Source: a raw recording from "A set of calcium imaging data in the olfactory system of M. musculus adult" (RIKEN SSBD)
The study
In vivo two-photon GCaMP imaging of the adult mouse olfactory system (sensory neurons, their axon terminals in glomeruli, and mitral/tufted cells), comparing activity during nasal airflow and during odors at several dilutions.

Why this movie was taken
It is one trial of many in a series on mechanosensory (airflow) responses, not chosen for what it shows. It films olfactory sensory neuron cell bodies in the olfactory epithelium; the site and the use of an unnamed odor are inferred from a folder name. GCaMP (variant not recorded) brightens when calcium rises. Artificial sniffing is thought to cycle every 0.6 s. Stimulus times were not recorded; odor onset is estimated at about 49 s from sampled trials of the series. Both panels show the same 509 x 24 µm strip, 0.66 µm per pixel. Top: fluorescence in gray. Bottom: dF/F against the 42-47 s mean (black no change; red, yellow, white increasing; blue, cyan decreasing), blurred by 3 µm, detector offset not subtracted. The 282 frames, 0.106 s apart, each average 3 scans and cover 30.0-59.8 s of a 60 s recording. Motion and bleaching are uncorrected; airflow may move the tissue.

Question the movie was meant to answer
Does fluorescence in these cell bodies change during artificial sniffing or around the estimated odor time, and if so, where and when?

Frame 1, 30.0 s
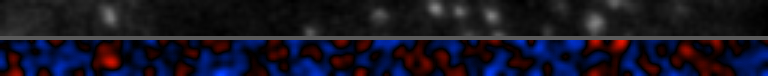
Olfactory sensory neurons are bipolar cells: a dendrite carries cilia into the nasal mucus, and an axon runs to a glomerulus in the olfactory bulb. From other work, each neuron generally expresses one odorant receptor type. Receptor activation drives Golf and adenylyl cyclase 3, and the cAMP they produce opens cyclic nucleotide-gated channels. Depolarization then opens voltage-gated calcium channels, so calcium rises in the soma, where GCaMP reports it. Some odorant receptors also sense mechanical stimuli through the same Golf and cyclase cascade [PMC7198493]. The trial asks whether sniff-like airflow alone raises somatic calcium, and whether the probable odor near 49 s adds to it.

The neurons are now in the pre-odor period, presumably with airflow cycling. About eight to ten somata stand out singly or in loose groups against dim epithelium, reflecting uneven GCaMP expression, resting calcium or depth in the focal plane. One isolated soma near one end of the strip is above its 42-47 s reference level, and so is an edge-cut soma beside a large one toward the other end. Either could hold more calcium now than later, or could sit slightly differently in the focal plane. Bleaching is a poor explanation, since the remaining somata read at or below their reference. Elsewhere, weak patchy increases and decreases ignore cell outlines and are probably noise, so no population-wide response is evident.

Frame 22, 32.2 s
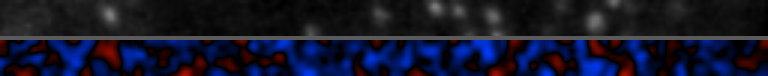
The sensory neurons show no lasting calcium event over these 2.2 s, but the tissue already carries a rhythm at the sniff period. Most somata swing by about 3-7% every 0.6 s, and dim epithelium without visible somata swings together with them by nearly 6%. Tissue moving with the airflow is the likeliest cause, because the isolated soma and the edge-cut soma beside the large one, if anything, swing the opposite way, as cells crossing a focal plane could. A small calcium component in step with the airflow cannot be separated from this.

The isolated soma near one end stays about 15% above its 42-47 s level throughout, and its lower reading at 32.2 s is within its scatter. The dim tissue around it and the other somata carry no such excess, which argues against bleaching or a general focus shift. This cell probably holds slightly more calcium than it will later, either from tonic entry or left over from activity before 30 s. GCaMP and slow calcium clearance would blur individual sniffs in such a signal.

The raised edge-cut soma beside the large one stays within its noise after 30.0 s.

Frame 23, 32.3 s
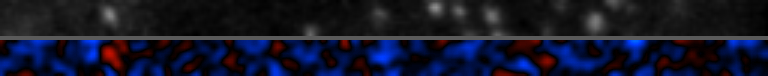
The sensory neurons show no new calcium event in this 0.1 s step, which is only about a sixth of the sniff cycle. The isolated soma near one end is again more clearly above its 42-47 s level, about 17% against 11% at 32.2 s. That supports reading the dip as fluctuation rather than calcium being cleared, and the rebound is within the cell's usual scatter, so it is not evidence of a fresh sniff-locked response either.

Several other somata and the dim epithelium read below reference together, at the low part of the shared sniff-period ripple. Because tissue without visible somata falls too, this low is better explained by airflow moving the tissue than by neurons losing calcium in step. The drop in the dim epithelium beside the isolated cell belongs to the same low, and where baseline fluorescence is so weak, photon or detector noise adds a sizeable fractional change.

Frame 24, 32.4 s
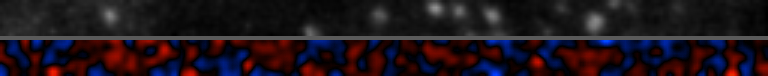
The sensory neurons still show no convincing calcium event; the strip has moved from the low to the high part of its sniff-period ripple. Most somata and the dim epithelium between them brighten together within 0.1 s, by 10-25% in several cells. The step includes frame noise, but its timing fits the 0.6 s rhythm seen since 30 s. Because epithelium without visible somata takes part, airflow displacing the tissue is likelier than many neurons firing together.

The soma between the brighter group and the nearest edge-cut soma goes from well below its reference to slightly above it. GCaMP can brighten quickly, but this cell follows the shared ripple, so movement through the focal plane, with noise added, is the simpler explanation.

The isolated soma keeps an excess of about 11%, and stands out less only because the tissue around it has brightened. Its slightly raised calcium therefore continues, without following the strip-wide swing.

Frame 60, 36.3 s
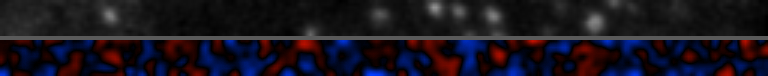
The isolated soma near one end begins to lose its slight excess during these 3.9 s, from about 15% above its 42-47 s level up to 34 s to about 8% after 35 s. Its position and shape do not change, and neither the dim tissue around it nor the other somata decline with it. Calcium slowly falling in this one cell therefore fits better than bleaching or strip-wide focus drift. It may be clearing calcium from earlier activity, or its tonic calcium entry, perhaps airflow-driven, may be waning.

The 33.7 s reading is probably not a discrete response, because it spreads past the soma into dim epithelium and fades quickly, as movement or noise would.

The large soma toward the other end shows no net excess. It swings by about 7% with each 0.6 s cycle, as several other somata and the dim epithelium do at a few percent. Over roughly six sniffs this ripple neither grows nor leaves the cells brighter, so repeated airflow brings no shared build-up of calcium. Its presence in soma-free tissue makes airflow-driven movement the likelier source, though a small calcium component could be hidden within it.

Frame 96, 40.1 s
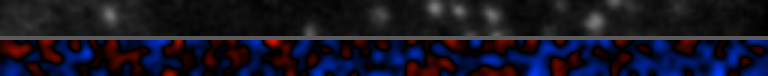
The isolated soma continues its slow decline, standing on average about 6-7% above its 42-47 s level over these 3.8 s and less at the end. No other cell shows a matching drift, so the change belongs to this neuron: probably calcium still being cleared, or a tonic influx that is fading, rather than bleaching of the field.

The sensory neurons otherwise show no new calcium event across roughly six sniffs. The large soma toward the other end averages close to its reference and simply swings about 7% with each cycle, so its weakly raised and lowered readings are phases of the ripple. Near the brighter group, the dip at 38.2 s is likewise a low of the ripple: the somata there, the large soma and the dim epithelium fall together and are back near reference a tenth of a second later. Calcium clearance could not reverse that fast across unconnected cells, whereas a small displacement of the tissue could.

Repeated airflow therefore moves the signal rhythmically but still produces no visible shared build-up.

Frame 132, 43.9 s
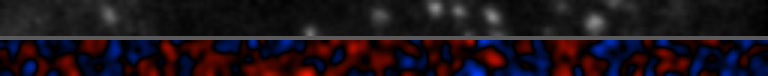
The isolated sensory neuron finishes its slow decline: its excess shrinks to about 3% by 40-41 s and is within noise from 41 s. Because it had almost gone before the 42-47 s reference period began, this is not just that cell's own mean being set to zero. The neuron has probably returned to its resting calcium over about ten seconds, although a very local focus change cannot be wholly excluded.

The sensory neurons otherwise show no convincing calcium response over about six more sniffs. The somata and the dim epithelium continue to brighten and dim together at the 0.6 s period, by about 5-7% in most cells, and this is why decreases dominate some moments and increases others. The large soma follows this shared rhythm rather than firing alone.

At 43.9 s the edge-cut soma between the isolated cell and the brighter group, one soma of that group and the large soma all read high. They do so together at the high part of the ripple, so tissue movement accounts for them better than separate calcium rises.

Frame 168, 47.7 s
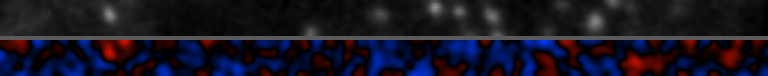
The isolated soma near one end brightens slightly between 47.4 and 47.7 s, and this could be a small calcium rise. It sat near or slightly below its 42-47 s level from 44.5 to 47.3 s, then reads 6-7% above it before reaching 16%. The increase comes while weak decreases dominate much of the strip, so a general brightening does not explain it. This cell's part in the sniff-period ripple runs opposite to most others, so movement supplies some of the change, but that ripple is only about 2% here. Bleaching would not raise it. The change precedes the estimated odor onset by over a second, but that time is uncertain, and so brief an increase cannot establish a response.

The large soma reads slightly high at 44.5-46.4 s and low at 47.1 s, but on average it stays near reference and only swings with the 0.6 s cycle. The other somata and the dim epithelium share the rhythm at about 4-6%. About six more sniffs thus produce the same ripple, probably from tissue movement, and no population-wide build-up of calcium.

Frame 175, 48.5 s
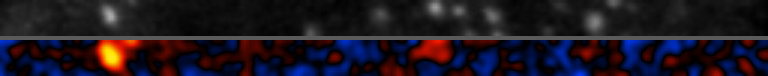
The isolated sensory neuron now shows the first convincing calcium rise of the trial. Its soma is close to reference at 48.0-48.1 s, lifts weakly at 48.2 s, then brightens steeply to about 48% at 48.3 s and 67% at 48.5 s, far beyond earlier fluctuations. The increase fills the cell's outline and the raw fluorescence rises too, while most other somata stay near baseline, so strip-wide movement or a laser fluctuation is unlikely. Probably the neuron has depolarized and calcium is entering faster than it is cleared. The small 47.7 s brightening had faded by 48.0 s, so this rise starts on its own.

A dim spot at the strip's edge beside this soma rises with it, perhaps a partly visible neighbor or part of the same cell. One soma in the brighter group is weakly raised at 48.5 s, but only in that reading.

In three other trials of this field the same neuron starts to rise at the same time, so the event is locked to something delivered in the trial and is not spontaneous firing. It slightly precedes the estimated odor onset, an uncertain time. An odor activating one receptor type could explain such selectivity; a change in airflow made at the same moment remains possible.

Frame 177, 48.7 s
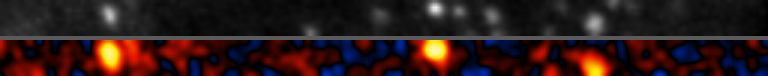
Two more sensory neurons now join the isolated one and its edge-cut neighbor, so calcium is rising in at least three separated cells within about 0.4 s. The brightest soma of the group climbs from 17% at 48.5 s to 93% at 48.7 s, making its weak 48.5 s reading the start of this rise. The large soma toward the other end follows from 48.6 s and stands at about 43%. Its increase lies off-center, so slight movement may contribute, but its raw fluorescence also rises. The isolated soma holds near 88% between 48.6 and 48.7 s.

Near-synchronous onset in scattered cells, with most neighbors near baseline, suggests a shared stimulus acting on selected neurons. Odor is the likeliest cause, since no comparable response appeared during the preceding airflow cycles; onset is probably slightly before the estimated 49 s. The same cells start within about 0.1 s of these times in three other trials, so the pattern belongs to the stimulus and these neurons. The staggered starts could reflect odor arrival through mucus, receptor sensitivity or cAMP-cascade delay. The weak increases spreading through dim epithelium at 48.7 s coincide with the high part of the sniff-period ripple, so tissue movement probably explains most of them.

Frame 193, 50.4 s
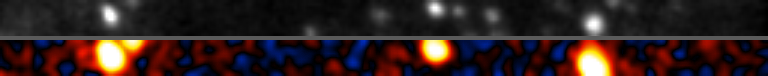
The responding sensory neurons now follow different calcium time courses. The isolated soma is still climbing, from about 120% above reference at 48.9 s to 170% at 49.5 s and 210% at 50.4 s, with ever smaller gains. The brightest soma of the group rises fastest, peaks at 135-140% around 49.1-49.5 s, and has slipped to about 120% by 50.4 s. The large soma climbs most slowly and throughout, from about 40% at 48.9 s to 85% at 49.5 s and near 140% at 50.4 s; it brightens in place in the raw signal, so movement alone is unlikely. Calcium still accumulating two seconds after onset makes a continuing stimulus, probably odor, likelier than a brief one.

Differences in receptor sensitivity or odor access through mucus could explain the staggered timing. In other imaging of these somata, response shape and delay also vary from cell to cell [PMC9354957]. The early peak might reflect adaptation: accumulated calcium acts through calmodulin to inhibit the cyclic nucleotide-gated channels [PMC7198493].

The dim spot beside the isolated soma is now distinct and has more than doubled its signal, probably a fourth responding cell cut by the edge. Other somata stay near baseline. The sniff-period ripple seen before onset continues, but the large soma still climbs straight through it.

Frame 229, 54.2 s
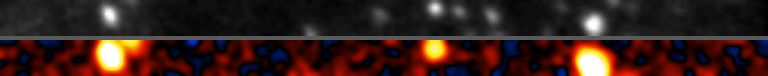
The responding sensory neurons pass their peak, each at its own pace. The isolated and large somata go on gaining calcium signal until about 51.5-52 s, reaching roughly 230% and 175% above reference, and then start to fall, to about 210% and 150% by 54.2 s. Detector clipping in their brightest parts makes these falls look smaller than they are. The edge-cut cell beside the isolated soma peaks at about 160% near 51.5 s and is down to about 110%. The brightest soma of the group, which peaked earlier, drops from about 120% to 78%.

Once calcium entry slackens, pumps and exchangers outpace it; in other work the exchanger NCKX4 removes the calcium that entered during the odor response [PMC8092659]. Three cells turning over within half a second of one another would fit the odor thinning or ending, or adaptation advancing similarly in them. The earlier decline of the group soma still needs a cell-specific cause, such as faster adaptation or a less sensitive receptor.

No further visible soma is clearly recruited, although a dim patch at the edge of the strip beside the large soma gains about a fifth, perhaps a process or stray light of that cell. The weak readings near the other edge-cut soma follow the sniff-period ripple, which continues in responding and silent cells alike.

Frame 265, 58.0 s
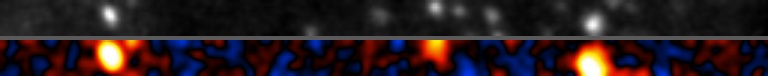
All four responding sensory neurons keep losing calcium signal, slowly and together. From 54.2 to 58.0 s the isolated soma goes from about 210% to 165% above reference, the large soma from 150% to 125%, the edge-cut cell from 110% to 70%, and the brightest soma of the group from 78% to about 50%. The non-responding somata change by only a few percent, so bleaching or a strip-wide dimming cannot explain this.

A shared decline fits the odor stopping or thinning in the mucus, while adaptation at different rates remains possible. The edge-cut cell loses a larger share of its signal than the isolated soma beside it, which suggests a separate neuron rather than light spreading from that soma. The slow fall over several seconds suggests calcium entry is tapering while pumps and exchangers clear the excess, although GCaMP's own decay also slows the readout.

No new soma responds. The sniff-period ripple persists at about 4-5% in silent somata and dim epithelium. In the responders it amounts to about 2-5% of their raised brightness, no larger a share than before the odor time, so it looks like the same tissue movement and not like calcium pulsing with each odor-laden sniff.

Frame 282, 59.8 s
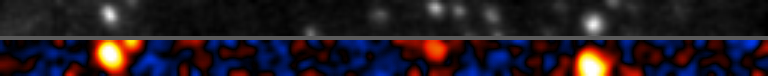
The responding sensory neurons end the recording with calcium still raised and still falling. By about 59.5 s the isolated soma is near 145% above its 42-47 s level and the large soma near 110%, each roughly two thirds of its peak. The brightest soma of the group is near 40%, about a third of its peak. Calcium removal is probably outpacing a reduced entry, but no cell returns to baseline, so the full recovery and the odor's end cannot be timed.

The partial cell beside the isolated soma fluctuates around 55-70% without a clear further fall in these 1.8 s. It remains well below its own peak, so it shares the general decline, with noise at the strip's edge obscuring its last steps.

The group soma reads lower at 58.6, 59.2 and 59.8 s because these moments fall on successive lows of the 0.6 s ripple. The large soma and dim epithelium dip in the same rhythm, as they did before the odor time, so airflow-driven movement is likelier than sniff-locked calcium, though a small calcium part is not excluded. No new soma responds.

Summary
Each olfactory sensory neuron samples the mucus with ciliated receptors. In other work, receptor activation raises cAMP, opens cyclic nucleotide-gated channels and depolarizes the cell, so calcium enters the soma and GCaMP brightens. From 30 to about 48 s, roughly thirty sniffs produced no large or lasting rise, but a small ripple at 0.6 s ran through the strip: about 3-7% in most somata and about 5% in epithelium without visible somata, probably tissue movement. The isolated soma started about 15% above its later level and declined to it by 41 s, while its surroundings did not change; earlier activity being cleared or fading tonic entry would fit.

At about 48.2-48.3 s the isolated soma and an edge-cut spot beside it, probably a fourth neuron, brightened steeply. The brightest soma of the group followed from about 48.5 s and the large soma from about 48.6 s. Most other somata stayed near baseline, which suggests a shared stimulus, probably odor, acting on selected neurons. The group soma peaked near 49.1-49.5 s at about 135-140%. The isolated and large somata climbed until about 51.5-52 s, to roughly 230% and 175%, and the edge-cut cell peaked near 51.5 s. All then declined; near 59.5 s the isolated and large somata kept about two thirds of their peak, the edge-cut cell about two fifths and the group soma a third.

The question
The movie answers partly. Fluorescence clearly changes near the estimated odor time: three separated somata and one probable partial cell rise from about 48.2-48.6 s and remain above reference at 59.8 s, while most visible somata do not respond. Raw brightening within cell outlines argues against movement alone. Three other trials of the same field show the same four responders in nearly the same order and timing, so the response is locked to the trial and not spontaneous. Odor is the likeliest cause, but no stimulus time was recorded, so the link is inferred.

For sniffing, fluorescence does change at the sniff period, throughout the recording and in the other trials. The ripple is shared by soma-free tissue, runs opposite in the isolated soma, accompanies a rhythmic soma displacement of about 0.2 µm, and takes no larger a share of the responders' brightness after the odor time. These features favor airflow moving the tissue. A small rhythmic or tonic calcium response is not excluded, because there is no airflow-off period for comparison, and no build-up over successive sniffs is seen.

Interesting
1. The responders keep different time courses: the group soma peaks about 2 s before the isolated and large somata and fades further. The difference repeats in the other trials, so it belongs to the cells or their position. Receptor sensitivity, adaptation or local odor access could cause it. Trials across dilutions, with timed odor pulses, would help separate these.

2. Calcium remains raised for over 11 s after onset, falling slowly from about 52 s in the strongest cells. This could mean continuing odor with adaptation, odor retained in mucus, or slow calcium extrusion and GCaMP decay. Persistence is clear, its source is not. Recording odor concentration at the nose, extending the recording, and slowing calcium extrusion, for example in mice lacking the exchanger NCKX4, could distinguish them.

3. The isolated soma and its edge-cut neighbor begin together, but the neighbor loses a larger share of its signal. That argues against light spreading from the isolated soma and favors a second neuron, perhaps with a similarly tuned receptor, with moderate confidence. A z-stack, a panel of odors and receptor identification in the imaged cells would test this.

